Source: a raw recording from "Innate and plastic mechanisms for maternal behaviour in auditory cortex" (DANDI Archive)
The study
Mouse pups away from the nest emit ultrasonic distress calls, and virgin females can learn to retrieve them while co-housed with a mother and litter. The authors image calcium in excitatory or inhibitory neurons of female auditory cortex during tones, pup calls and calls morphed in tempo, asking how much call sensitivity is innate and how experience and oxytocin shape it.

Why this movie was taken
It is one of many recordings across animals, cell types and sounds, not chosen for what it shows, and may be uneventful. In vivo two-photon imaging of left auditory cortex in a pup-experienced (co-housed) virgin female, C57BL/6. The single grey panel shows a calcium indicator (type not recorded) in inhibitory neurons; a cell brightens as calcium rises with firing. Pup calls with changed inter-syllable intervals were played (the session name includes 71b, a call listed as prototypical), but sound times are not stored. The excerpt is 230 frames over 58.62 s, about 0.256 s apart (raw frames 847-1080 of 1220). A 5-frame running mean (1.3 s) blurs fast changes; 1.1 px smoothing, fixed contrast, enlarged 1.5-fold. No motion or bleaching correction; flickering grain is photon noise; scale unknown; orientation may be rotated or mirrored.

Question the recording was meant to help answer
How, if at all, does the activity of inhibitory neurons in an experienced female vary with the tempo of pup calls?

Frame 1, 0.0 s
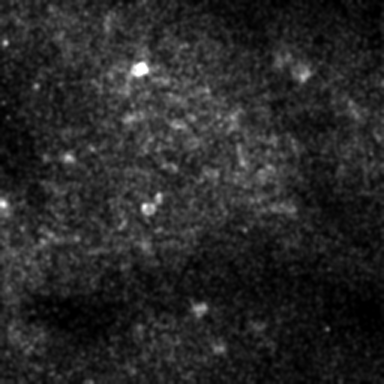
Inhibitory interneurons make up only a small share of cortical neurons, and here they appear as a few scattered cell bodies in a dim mesh of their own dendrites and axons. In auditory cortex generally, sound-driven excitation recruits these cells, and the GABA they release restrains pyramidal neurons within milliseconds, sharpening spike timing and limiting how responses sum across successive syllables. Such inhibition could help determine which call tempos excite the cortex, and in other work maternal experience and oxytocin reshape its balance with excitation. Spiking admits calcium through voltage-gated channels, so the indicator should brighten and then fade over about a second as calcium is cleared. Slow signals like this can show which calls recruit a cell, but not spikes locked to single syllables.

At this moment the cells differ widely in brightness: one soma is saturated, while a pair near the centre is moderate, the larger with a pale middle suggesting indicator kept out of the nucleus. A short, thin segment nearby is probably a dendrite. Dark zones across the lower tissue may lie beneath surface vessels. A single frame cannot separate firing from indicator expression or depth, so this is a starting level, not evidence of a call response.

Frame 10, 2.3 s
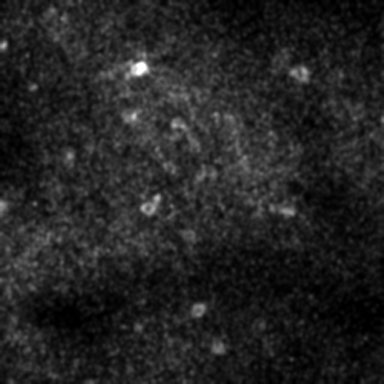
The cortex has most likely moved slightly in depth, bringing different levels of the same interneurons into the imaging plane, so this interval gives no clear sign of a firing change. Over about two seconds, the larger central cell and the lower soma change from nearly filled spots to thin rings. This is the expected cross-section through the middle of a soma whose indicator stays out of the nucleus, and calcium entry alone would not reshape a cell this way. Meanwhile, the probable dendrite fades, the cell at the left edge dims, and a curved soma-like profile with a faint trailing process emerges below the brightest cell.

Gains and losses together fit tissue displacement, perhaps from the animal moving, better than shared recruitment by a call, although a small calcium rise in the emerging profile cannot be excluded. The smaller member of the central pair now meets the larger, so it may be a proximal dendrite rather than a second cell. The brightest soma stays saturated, hiding any further rise.

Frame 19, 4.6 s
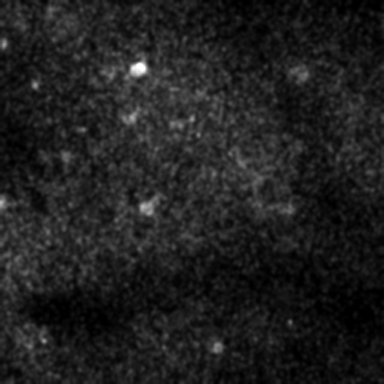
The imaging plane most likely keeps moving through the cortex, so the interneurons are being cut at new levels rather than changing their firing together. The clearest evidence is the ring-shaped lower soma, which fades from about 2.6 s and is gone by 3.6 s. Calcium clearance would normally return a cell to its resting brightness, and this one was only moderately bright to begin with. Over the same second the curved profile and its trailing process dissolve and the upper-right soma dims, while small bright points appear elsewhere, probably dendrites cut in cross-section. Most of the change is over by 3.6 s, suggesting a brief shift followed by a steadier position.

The central soma stays in view, and its neighbour is now a tapering extension, strengthening the case for a proximal dendrite. The curved profile's fading with the others weakens the idea that it carried a calcium rise. No call response can be identified here.

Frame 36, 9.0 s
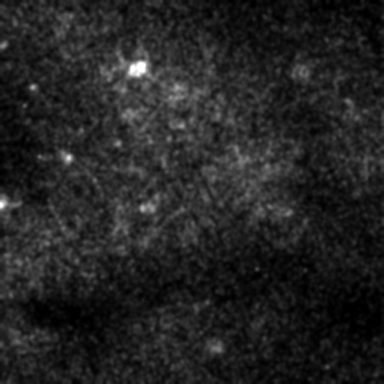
The interneurons' fine processes brighten across much of the field late in this interval, so a shared calcium rise is the likeliest explanation, with some depth change added. From about 8.2 s the neurite mesh right of centre climbs, reaching roughly a quarter above its earlier level by 9.0 s, and about three quarters of the field rises with it while the tissue moves little sideways. Dendrites and axons would load with calcium together if many cells fired or shared input, whereas a new cutting level should brighten some regions and darken others. The left-hand soma also gains about two fifths, and thin processes, probably dendrites, appear near it, near the left-edge cell and just above the brightest soma.

Earlier, the left-edge cell brightens by nearly half between 4.6 and 6.7 s and partly fades by 8.7 s. This may be a transient of its own, though the cell sits at the margin of the view. Meanwhile the lower soma blurs, the central soma breaks into two small patches and the upper-right soma looks more ring-like, so the plane is probably not perfectly steady either.

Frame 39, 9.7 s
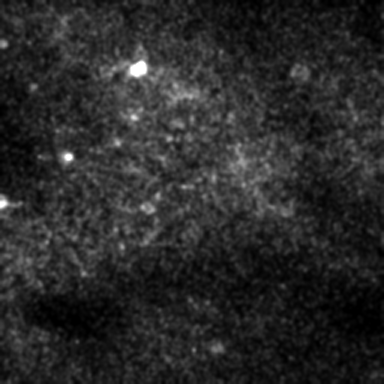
The interneurons and their neurites are taking part in a field-wide calcium rise, and the left-hand cell is now a stronger candidate for real firing. Between 9.0 and 9.7 s the mesh brightens by a further fifth or more, nearly every part of the field is above its level at 7.4 s, and the left-hand, left-edge and brightest somata all climb together. The left-hand soma gains about two fifths in this short time and becomes rounder as it approaches saturation. Common excitatory drive to the network would do this, filling somata and neurites together.

Some depth change continues. The thin curved process beside the left-hand soma fades as that soma brightens, although it may belong to another neuron, while the central soma's two patches rejoin as a small ring and a diffuse patch below the brightest soma condenses to a point. Those local changes cannot explain a rise over almost the whole field. Because the averaging windows overlap heavily, the onset may have been more abrupt in the tissue. The recruitment is shared, but without sound times it cannot be assigned to a call or tempo.

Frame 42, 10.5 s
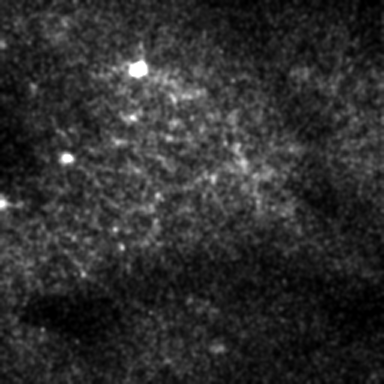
The field-wide calcium rise in the interneurons reaches its peak here. By 10.5 s the mesh right of centre is about three quarters brighter than at 7.4 s, and virtually the whole field has risen, by nearly half on average. The left-hand soma brightens further into saturation while the left-edge and brightest somata hold their highest levels. The ring-shaped upper-right soma and the lowest soma do not brighten, so stronger illumination is not the cause. Broad synaptic input or many cells firing together would load somata and neurites in this way and briefly raise inhibition across the area.

The mesh also sharpens into short bright segments, and a thin, beaded process, probably a dendrite or axon, can be followed from it toward the central soma. That soma's ring is intact at 10.0 s, breaks up by 10.2 s and has merged with the mesh by 10.5 s. Calcium would not erase an outline, so some depth shift probably accompanies the rise, although the brighter neurites also help to hide the soma. A sound could drive such an event, and so could a change in arousal; the movie alone cannot tell which.

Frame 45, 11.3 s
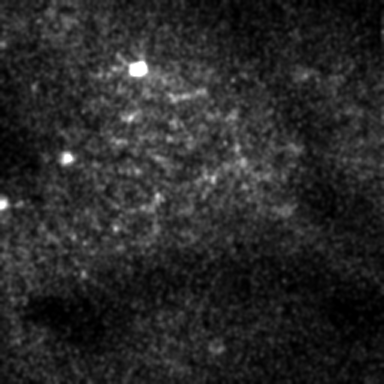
The mesh of interneuron dendrites and axons dims as the field-wide event begins to decay, most likely because calcium is being cleared. Right of centre, the diffuse signal loses nearly a fifth from 10.5 to 11.3 s while several bright points keep their positions, and the rest of the field falls more gently. Calcium would be pumped out over about this time once shared input ended. Out-of-focus signal would also fall if the plane moved, but the tissue hardly shifts sideways here.

The left-hand, left-edge and brightest somata stay near their peaks. Their slower fall could mean continued spiking, slower clearance from a large cell body or a decay hidden by saturation.

Other cells favour some added depth change. The lower soma turns from a filled patch into a small ring, probably cut through its nucleus. The brightest soma gains a second process by 10.8 s, most likely a dendrite, while its upward one fades at 11.3 s. A thin segment below and to its right, probably another neurite, sharpens as its surroundings darken. The time of any sound is unknown, so the shared event still cannot be assigned to a call.

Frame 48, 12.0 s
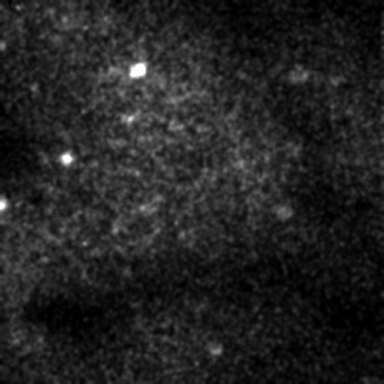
The interneurons' shared calcium event is nearly over in the neurites, while the tissue begins to move. The mesh right of centre falls from 11.3 to 12.0 s almost to the level it had before the event, completing a rise and fall of about three to four seconds over the whole field. That course fits calcium clearance better than passage through a thin layer of neurites. The left-edge and brightest somata start to dim too, although the left-hand soma stays close to its peak.

Movement adds to the late changes. From about 11.5 s the tissue slides slightly sideways, the thin segment near the brightest soma fades almost along its whole length, and the bright points right of centre blur into the background. The upper-right soma becomes more distinct, a compact rounded profile, probably another soma, emerges at the right side of the mesh, and the lower soma's ring becomes a small bright-edged patch. Those outline changes favour a new cutting level.

The left-hand soma has not yet decayed, so its own transient is incomplete, and no sound can be linked to the event.

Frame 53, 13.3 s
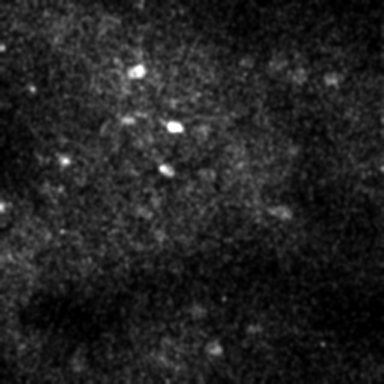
Two interneuron somata below the brightest cell probably start to fire, although the tissue is moving at the same time. The nearer one is only a faint patch at 12.0 s, more than doubles in brightness and saturates by about 13.1 s, with a short process, probably a dendrite, on its left side. The farther one appears by 12.5 s and also more than doubles, as an oval more intense at one end. Soma and dendrite filling together is what spiking would do, and their climb over about a second could be a much faster step spread out by the averaging.

The tissue slides by only a small fraction of a soma width, but a depth change probably goes with it, since a dim profile at the far upper right also strengthens, a curved neurite appears and the cell right of the mesh elongates. A new cutting level could therefore supply part of the pair's rise.

The left-hand and left-edge somata lose about two fifths of their brightness, a plausible late decay after the field-wide event just ended. The left-hand profile also shrinks and shifts slightly, so displacement may hasten its fall.

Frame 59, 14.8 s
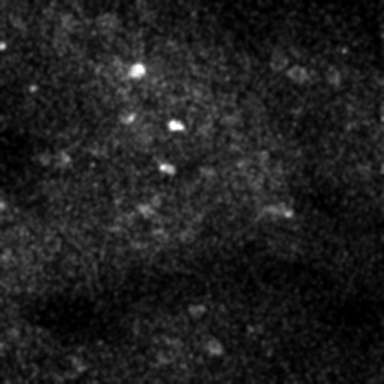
The nearer of the two newly bright interneurons stays active, which favours firing over displacement as the cause of its emergence. The tissue slides back toward its average position between about 13.3 and 14.8 s, yet this cell remains close to saturation, with only a slightly smaller profile. The farther one dims by about a fifth to 14.3 s and partly recovers by 14.8 s, keeping one bright end, so its firing may be uneven, although a changing section could do the same.

The left-hand soma completes its decay. It has been falling since about 12.5 s and by 14.8 s is a faint, irregular patch near its earlier resting level, having risen with the field-wide event and outlasted it. Calcium clearance explains most of this course, but its compact outline is lost too, so movement probably contributes.

The left-edge cell declines along with it, and the far upper-right soma dims, while a cell beside the latter takes on a ring-like profile and the brightest soma's two-lobed profile rounds up. Some of these are depth effects. A few cells are therefore active at different times, but no call can be assigned.

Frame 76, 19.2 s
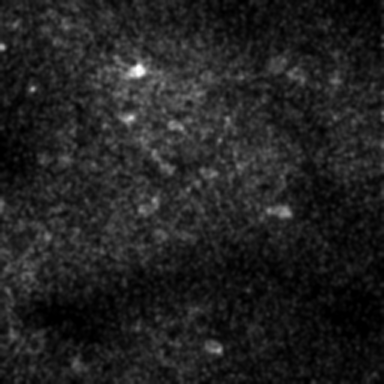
Several interneurons probably fire together and complete calcium transients here. A soma farther below the two that emerged earlier is only a faint patch at 14.8 s, brightens by 15.6 s, peaks near 16.4 s and sinks back almost to its starting level by 19.2 s. The farther of the earlier pair, which had brightened again by about 15.5 s, dims from 15.9 to about 17.4 s, and the nearer one leaves saturation around 16.9 s, then fades over about two seconds. All three stay in place while the tissue is steady, as expected if calcium is being pumped out after spiking.

The right-of-mesh and far upper-right somata also brighten by a third or more and peak near 16 s, so recruitment is wider than these three cells. The diffuse mesh does not rise, which separates this from a field-wide event and suggests input reaching a subset of interneurons.

Their offsets are staggered, and the nearer cell's long saturation could reflect repeated firing. A thin neurite and a beaded process appear by 19.2 s as the mesh starts to brighten again. Without sound times, a call tempo cannot be credited.

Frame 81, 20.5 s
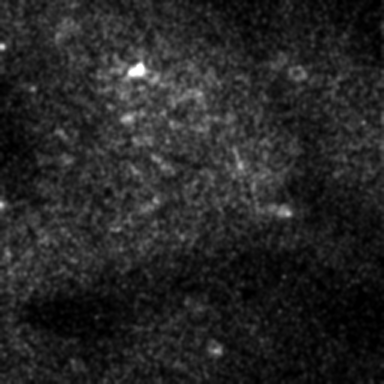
The interneuron network begins another field-wide calcium rise. Between 19.2 and 20.5 s the neurite mesh brightens by about a fifth, continuing a climb that began near 18.4 s, and about nine tenths of the field is now above its level at 18 s. The left-edge cell gains about half late in the interval and the brightest soma's saturated area grows. Somata and neurites rising together over the whole field fit shared input better than a change of plane, particularly as the tissue hardly moves sideways.

The same loading could bring fine processes into view. A thin, straight segment ending in a bright point, probably a dendrite or axon, sharpens from 19.5 s onward, and another becomes visible leading toward the right-of-mesh soma by 20.5 s. Some depth change probably contributes, because the beaded process near the centre fades from about 19.7 s, a diffuse upper-right cell becomes a neat ring by 20.0 s as its neighbour dims, and the lower soma loses its ring for a compact patch.

The nearer of the recently active somata below the brightest cell stays low, so its transient is finished and it does not join this early phase. No sound can be assigned.

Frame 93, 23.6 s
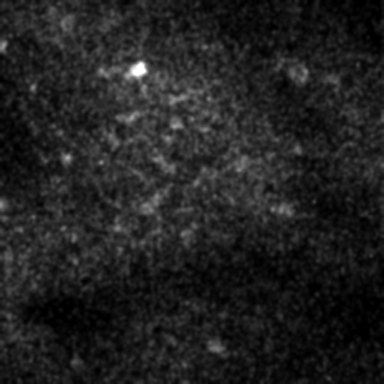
The nearer of the recently active interneurons fires again briefly, together with at least two others. It is faint at 20.5 s, brightens in its previous place to a peak near 22.3 s and is almost back to its starting level by 23.6 s. The soma farther below, active near 16 s, brightens by more than half and peaks at about 22.5 s, as does a dim soma in the lower left. The tissue stays almost still until 23.0 s, so a burst of spikes followed by calcium clearance explains these peaks well, with averaging softening the onset. The farther member of the pair rises only slightly.

This follows the field-wide brightening, which holds until about 21.5 s and then declines slowly, with the brightest soma near saturation throughout. Some interneurons thus seem to peak a second or more after the general rise, which could reflect a later input or slower recruitment.

The tissue begins a small sideways movement by 23.6 s, and the straight neurite breaks up while new thin processes emerge, so the end of the decay is partly mixed with displacement. The coordinated activity is clear enough to note, but no call can be tied to it.

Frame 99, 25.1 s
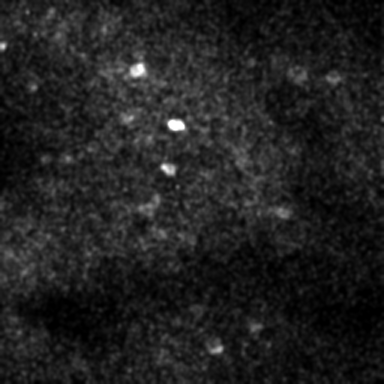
The two interneurons below the brightest cell fire again, for they occupy the same places as the pair that brightened near 13 s. The nearer one is fading at 23.6 s, brightens by 24.1 s and is largely saturated by 24.6 s. The farther one follows from about 24.3 s and nearly doubles by 25.1 s. The averaging could stretch an abrupt calcium step into ramps like these, and their apparent quarter-second lag may only reflect a weaker response in the farther cell.

The tissue makes a small sideways movement near 24 s and is almost back by 25.1 s, yet both cells are brightest after it has returned, so displacement alone is a poor explanation. A faint soma near the lowest one also more than doubles with the pair and may belong to the same active group.

Meanwhile the fine neurites fade and the left-hand soma dims, as clearance after the earlier field-wide rise would produce, while the far upper-right cell becomes a clearer ring and the lower soma a bright-edged crescent, probably from a depth shift. A repeated sound could recruit the pair again, but so could internally generated input.

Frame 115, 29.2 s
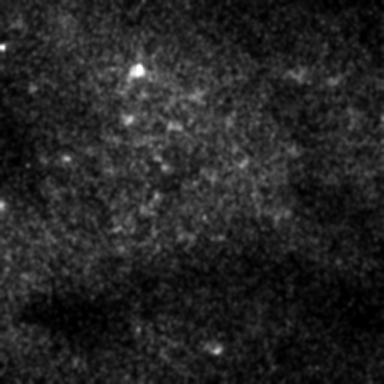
The two interneurons below the brightest cell lose calcium with nearly stable outlines while the tissue is steady, the decay expected after firing. The farther one fades from about 25.9 s and is only a weak patch by 27.9 s. The nearer one stays near saturation through 27.1 s, then dims by about two fifths to 28.7 s. Its longer plateau suggests continued or repeated spiking, which would prolong its GABA release, although saturation hides the peak. The faint soma near the lowest one holds and fades with the nearer cell, and the soma farther below, active near 16 s, shows only a small rise near 25.6 s.

The same order, farther cell first, ended the pair's first episode, so these are recurring transients in the same two cells, perhaps through shared input. A repeated call could drive them, but so could spontaneous activity.

From about 28.2 s the mesh brightens again over most of the field, and by 29.2 s the left-hand, left-edge and brightest somata have all jumped up. Small neurite segments emerge at the same time. This looks like another field-wide calcium rise, and it begins as the pair is decaying, so the two groups of cells are not recruited alike.

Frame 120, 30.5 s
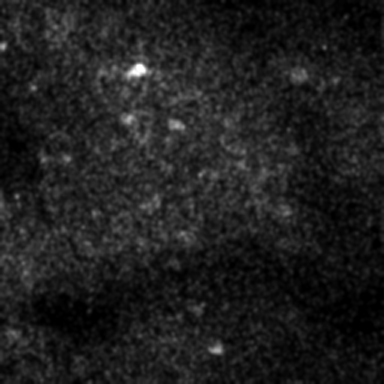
The field-wide calcium rise in the interneurons passes its peak and fades. The mesh is brightest near 29.2–29.7 s and is close to its earlier level by about 30.7 s. The left-hand and left-edge somata peak with it and then dim, and the brightest soma also rises and falls. This shared rise and decay over about two seconds repeats the behaviour of the same three cells in the event near 10.5 s, so they seem to be recruited with the surrounding neurites.

The nearer of the recently active pair below the brightest cell stays moderate throughout. It neither joins the rise nor rebounds, although its outline fills out slightly from 29.9 s, and its partner is almost lost from view. The pair therefore remains apart from the general event.

Some depth change may add to this. The pair of bright points near the centre, probably neurites, fades by 30.2 s, a thin line below the brightest cell is clearest at about that time, and the upper-right soma rounds up again by 30.5 s. A common input to the cortex, from a sound or from a change in arousal, could produce such an event, but nothing in the frames says which.

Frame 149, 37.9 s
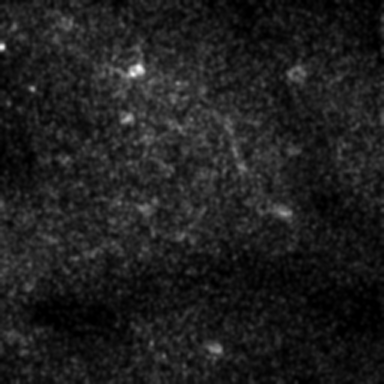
The two interneurons below the brightest cell, on its mesh side, fire again and then clear their calcium. The nearer one is moderate at 30.5 s, near saturation by 31.7 s and still so at 33.0 s, then falls sharply by 34.3 s. The farther one emerges by 31.7 s, peaks more weakly near 33.8 s and fades more gradually. Both stay in place while the tissue is steady and the brightest and lower somata change little, so a transient fits better than displacement.

They lie where the pair active near 13 and 25 s lay, so they are the same two cells. The shorter gap since their last episode argues against a strict rhythm, and the order of decay is reversed. Their coupling therefore looks loose. The mesh is flat during this bout, so firing in the pair does not require a field-wide rise, and no call can be assigned.

From about 36 s, a thin neurite and the right-of-mesh soma brighten together, possibly as one active cell. However, the upper-right soma becomes a ring and the brightest one gains processes by 37.9 s, so a change of depth may contribute.

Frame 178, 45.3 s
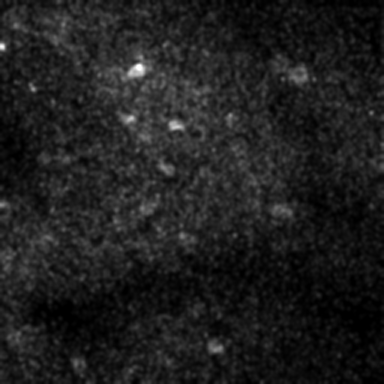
The interneuron network shows another short field-wide rise, and the pair on the mesh side of the brightest cell then fires again. The mesh brightens from 37.9 s, peaks near 38.9 s with most of the field about a quarter brighter, and has faded by 40.4 s. The long thin neurite is brightest and broadest during this rise, as calcium loading would make it, while the right-of-mesh soma gains little. The two pair cells are barely visible at first, emerge by 39.2 s and peak at 40.2–40.7 s as the mesh declines. They occupy the same places as in their earlier episodes, so a new bout in the same cells is the best reading.

Both dim by 42.2–42.7 s and partly recover by 44.0–44.5 s; by 45.3 s the farther one has faded while the nearer stays fairly bright. This could mean renewed spiking before full clearance, but the tissue moves sideways by about one and a half pixels between 41.5 and 43.0 s, just across the dip, so the second bout is doubtful.

The brightest and lower somata change little while the pair is active, so that recruitment looks selective. The sequence, general rise first and pair later, cannot be tied to call tempo.

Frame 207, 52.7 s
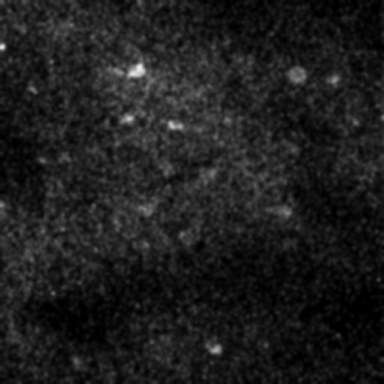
The two interneurons below the brightest cell fire again near 48.5 s. The nearer one dims to 46.8 s, then brightens by about half to its highest level since 41 s at about 48.4–48.6 s, and falls again by 49.9 s. The farther one rises and falls at almost the same time. Both keep their places, and the tissue hardly moves sideways, so a brief calcium transient is the best explanation. The neurite mesh brightens slightly over most of the field from 47.6 to 50.2 s, a weak counterpart of the earlier field-wide rises, and here the pair peaks within it.

The upper-right soma keeps its rounded outline and brightens by nearly half between 46.8 and 49.9 s, then drops by 50.7 s. It may have fired too, but it also loses and regains its outline, so a change of depth remains possible.

Afterward the nearer pair cell thins toward a narrow streak and the farther one fades to a faint patch by 52.7 s. The brightest soma stays bright and shows a thin process, probably a dendrite, from 50.2 s. From 51.5 s a far upper-right cell emerges, perhaps with a small calcium rise. No call can be assigned.

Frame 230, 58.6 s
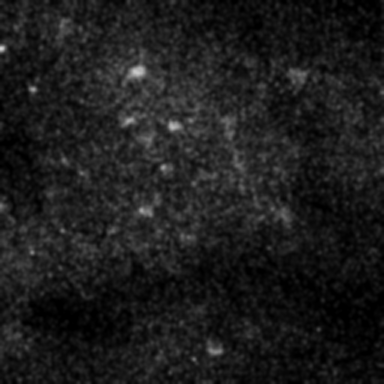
Most of these interneurons show no strong new firing, but the far upper-right cell probably finishes a small calcium transient. It dims from 52.7 s and is faint by 55.8 s, while its ring-shaped neighbour changes less and in no matching way.

The farther cell of the recurrent pair becomes visible again by 54.8 s, beside another soma closer to the mesh, as the nearer cell dims. It is modestly brighter until about 56 s, so a weak calcium rise is possible, but opposite changes in neighbouring cells also fit a small depth shift. The soma below them briefly becomes a ring with a short process, probably a dendrite. From 56.6 s a long, oblique neurite appears, running toward the right-of-mesh soma. After 57 s the tissue slides slightly sideways and the upper-right ring turns triangular with a fine process, so the last changes mix movement with activity. The nearer pair cell is compact and brighter at 58.6 s, and renewed firing is possible, but no decay has been seen.

The excerpt therefore shows two kinds of activity, repeated field-wide rises and bouts in a few selected interneurons. Without sound times, it cannot show whether call tempo drives either.

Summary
Inhibitory interneurons restrain cortical excitation through GABA; in auditory cortex generally, this helps shape responses to successive sounds. Their spiking lets calcium in, so the indicator follows bouts of firing over about a second rather than single spikes. Two patterns of activity stand out. First, the neurite mesh brightens across nearly the whole field at about 10.5 s (by nearly half on average), 20–22 s, 29.5 s and 39 s, and weakly near 48–50 s. The brightest, left-hand and left-edge somata peak with the first rise and, less strongly, near 29.5 s. Second, two neighbouring somata below the brightest cell fire selectively, near 13–16, 25, 32, 40 and 48.5 s, with a brief bout mainly in the nearer cell near 22 s. They keep the same positions throughout, so they are the same cells. Other somata join some bouts, notably near 16 and 22.5 s. Tissue displacement is real, especially at 2–4, 12–14, 24, 42–43 and after 57 s, and explains losses such as the lower soma's between 2.6 and 4 s, but not the field-wide rises.

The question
The movie does not answer whether interneuron activity varies with call tempo, because neither sound times nor intervals are known. It does show shared recruitment. The field-wide rises come roughly 9–10 s apart. In two other recordings from this mouse, one of the same field, comparable rises recur about every 10.2 s at nearly the same phase of the acquisition frame count, as a regular sound schedule would produce. The rises here fall within about two seconds of that schedule, so they are probably sound-related, though arousal or movement evoked by sound could contribute. The pair's bouts do not follow the same schedule. Different call tempos cannot be compared, saturation hides some peaks, and one recording cannot show an effect of experience or oxytocin.

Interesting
1. The field-wide rises may be population responses to repeated sounds, carried by interneuron dendrites and axons. Confidence is moderate: their spread and recurrence argue for it, but here the timing is looser than in the other recordings, and a calcium-independent change over the field is not fully excluded. Aligning them to the sound record, sorted by tempo, would test it directly.

2. The two neighbouring cells are active together repeatedly, often a second or more after a field-wide rise, with variable decay order. Shared input could do this, or electrical coupling, which synchronises some cortical interneurons (PMC5511827). Confidence is moderate that they fire together and low for the cause; paired recordings with subtype labelling would test it.

3. The left-hand soma is saturated at 10.5 s, faint by 19.2 s, partly recovered near 24 and 29.5 s and faint at the end. At 10.5 and 29.5 s it rises with the neurites and left-edge cell, so it may follow network drive or arousal; in auditory cortex, arousal changes interneuron activity in mixed and subtle ways (PMC10216262). Confidence is low to moderate. Pupil and running measurements alongside a calcium-insensitive second fluorophore would separate these from movement.

